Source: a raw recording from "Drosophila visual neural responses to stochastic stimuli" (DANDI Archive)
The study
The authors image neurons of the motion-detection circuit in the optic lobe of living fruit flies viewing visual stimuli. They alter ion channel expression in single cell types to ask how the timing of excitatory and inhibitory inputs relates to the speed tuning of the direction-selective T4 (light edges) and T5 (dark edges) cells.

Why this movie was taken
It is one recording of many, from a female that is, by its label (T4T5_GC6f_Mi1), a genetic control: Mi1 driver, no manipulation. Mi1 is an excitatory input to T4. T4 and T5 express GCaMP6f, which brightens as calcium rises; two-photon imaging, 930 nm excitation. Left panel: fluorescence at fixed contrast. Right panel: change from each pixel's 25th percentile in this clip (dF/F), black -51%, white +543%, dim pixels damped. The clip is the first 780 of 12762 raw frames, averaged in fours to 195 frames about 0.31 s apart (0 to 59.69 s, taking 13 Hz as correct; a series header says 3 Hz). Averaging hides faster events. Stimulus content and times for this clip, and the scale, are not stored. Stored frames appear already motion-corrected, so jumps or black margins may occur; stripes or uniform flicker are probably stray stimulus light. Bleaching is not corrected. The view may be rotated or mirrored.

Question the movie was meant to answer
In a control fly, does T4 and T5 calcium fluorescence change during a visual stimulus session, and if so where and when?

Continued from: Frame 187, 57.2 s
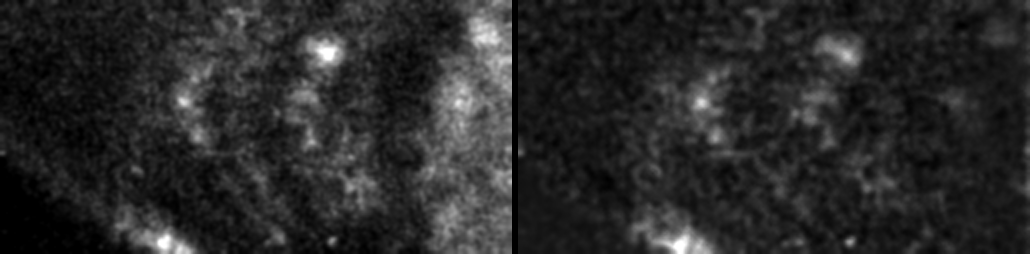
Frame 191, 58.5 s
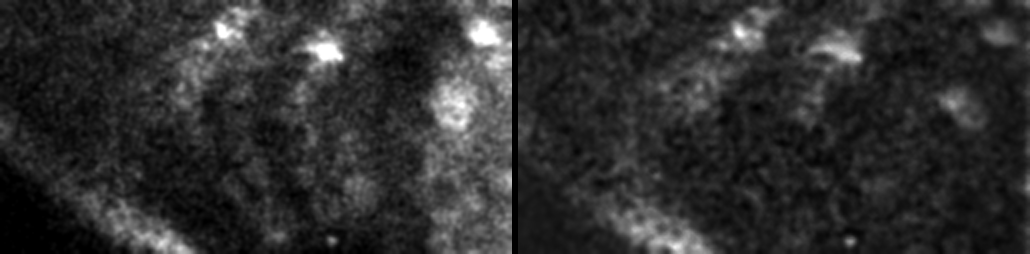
T4/T5 activity shifts toward the far end of the margin-side band, while one terminal group in the band toward the grainy region stays active. The main swelling in the margin-side row peaks near 2.8 dF/F at 57.5 s, is still bright at 58.2 s and has largely faded by 58.5 s. A branched cluster at that band's far end appears at 57.5 s and stays strong at 58.5 s. This handover over about a second fits neighbouring terminals taking up calcium in turn as a stimulus crosses the retinotopic map, and it repeats the course of 32 to 34 s. The intense spot holds near 2.9 dF/F throughout and gains a tapering arm, while the chain along its band breaks up.

The strip's bright stretch lengthens away from the end nearest the bands, and thin fibres are lit between it and the margin-side terminals at 57.8 to 58.2 s. These are probably axons linking a dendritic layer to the lobula plate.

In the grainy region a rounded body rises by about 1.3, so this is probably a T4 or T5 cell body sharing in the response; better focus could add to it. The brain's position barely changes over this second. No layer is filled end to end.

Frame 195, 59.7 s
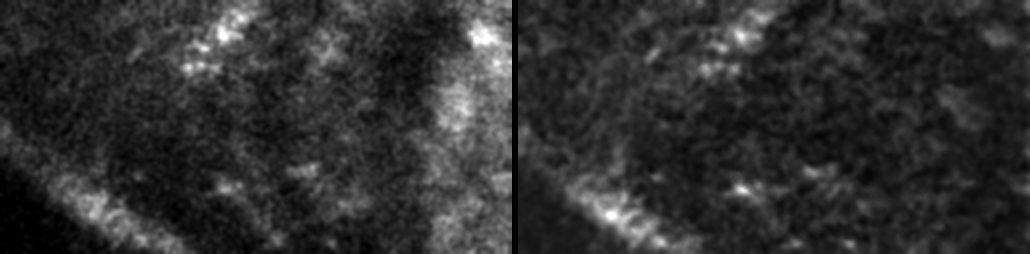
The first wave ends and a second one starts from the tapered end, as it did at 11 s. The intense spot in the band toward the grainy region loses its arm by 58.8 s and falls from 2.9 to 0.8 dF/F by 59.7 s, compatible with calcium clearance and GCaMP6f unbinding. The branched cluster at the far end of the margin-side band stays active and by 59.7 s resolves into a row of swellings. Meanwhile a beaded process lights up at the tapered end of that band at 58.8 to 59.1 s, lengthens into a rod by 59.4 s and gives way to the next terminals along at 59.7 s, the same places and order as at 11.1 to 11.7 s.

The strip's strongest stretch has moved to its middle, again as in the earlier sweep. The landmark spot keeps its brightness. The rounded body's signal halves, as a cell body clearing calcium would.

Over this minute, T4/T5 terminals, their probable dendritic layer and some cell bodies respond in repeated, travelling waves about 24 s apart. The timing shared with another control fly makes visual drive very likely, although the stimulus itself is not stored.

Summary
T4 and T5 compute the direction of light and dark edges. From other work, differently timed inputs let preferred motion depolarise them, calcium enters, and their axons carry the signal to four direction-specific lobula plate layers. GCaMP6f here shows bands, probably those layers; a grainy region, probably cell bodies; and a thin strip, probably a T4 or T5 dendritic layer, joined to the bands by curved fibres. Five responses stand out, each a wave passing from terminal to terminal along the bands. Those starting near 8, 32 and 56.5 s look alike and recur about every 24 s: terminals midway along the bands light first, activity runs to their far end, and the strip brightens from the end nearest the bands. At 11 and 59 s a second wave follows from the tapered end. The responses near 23 and 46 s lie about 23 s apart, bring in oblique fibres, and travel in opposite directions. Some cell bodies brighten too. The brain also shifts sideways, notably near 3, 8, 25 and 50 s, but the main rises remain after following these shifts. No layer lit from end to end at once.

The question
Yes, very probably. T4/T5 calcium fluorescence rises in axon terminals within the bands, up to about 5 dF/F, in the strip, up to about 4, and in some cell bodies, up to about 1.3. It does so at 8 to 15, 22 to 28, 32 to 36, 46 to 50 and from 56 s, with rest in between. Another control fly rises at almost the same times, which spontaneous activity or movement would not explain. Faint glow over unlabelled tissue climbs during the responses near 8, 32 and 56 s and falls during the other two, in both flies. If it is stray screen light, the first kind are light edges, favouring T4, and the second dark edges, favouring T5. The stimulus is not stored, so preferred direction and speed tuning cannot be read. A local edge activates a layer piece by piece, so the lack of whole-layer responses is expected.

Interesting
First, the two kinds of response use different fibres: an arc from the strip when the glow rises, oblique fibres when it falls. The arc could be T4 axons from medulla layer M10 and the oblique fibres T5 axons from the lobula. The strip also lit at 25 and 50 s, which this does not explain. Confidence is moderate; label T4 and T5 separately and present light and dark edges.

Second, the waves of 23 and 46 s run opposite ways and use partly different bands. Opposite edge directions and different directional subtypes could explain this. Confidence in the reversal is high, in the cause moderate; align the stimulus log and map receptive fields by layer.

Third, one site in the band toward the grainy region stays raised at about 12 to 25 and 35 to 49 s, when the glow is high, yet is at baseline around 5, 30 and 54 s. It may hold calcium under steady light, or respond to display flicker. Confidence that it recurs is high, in the cause low; hold the screen at fixed luminances, with a calcium-insensitive marker for movement.

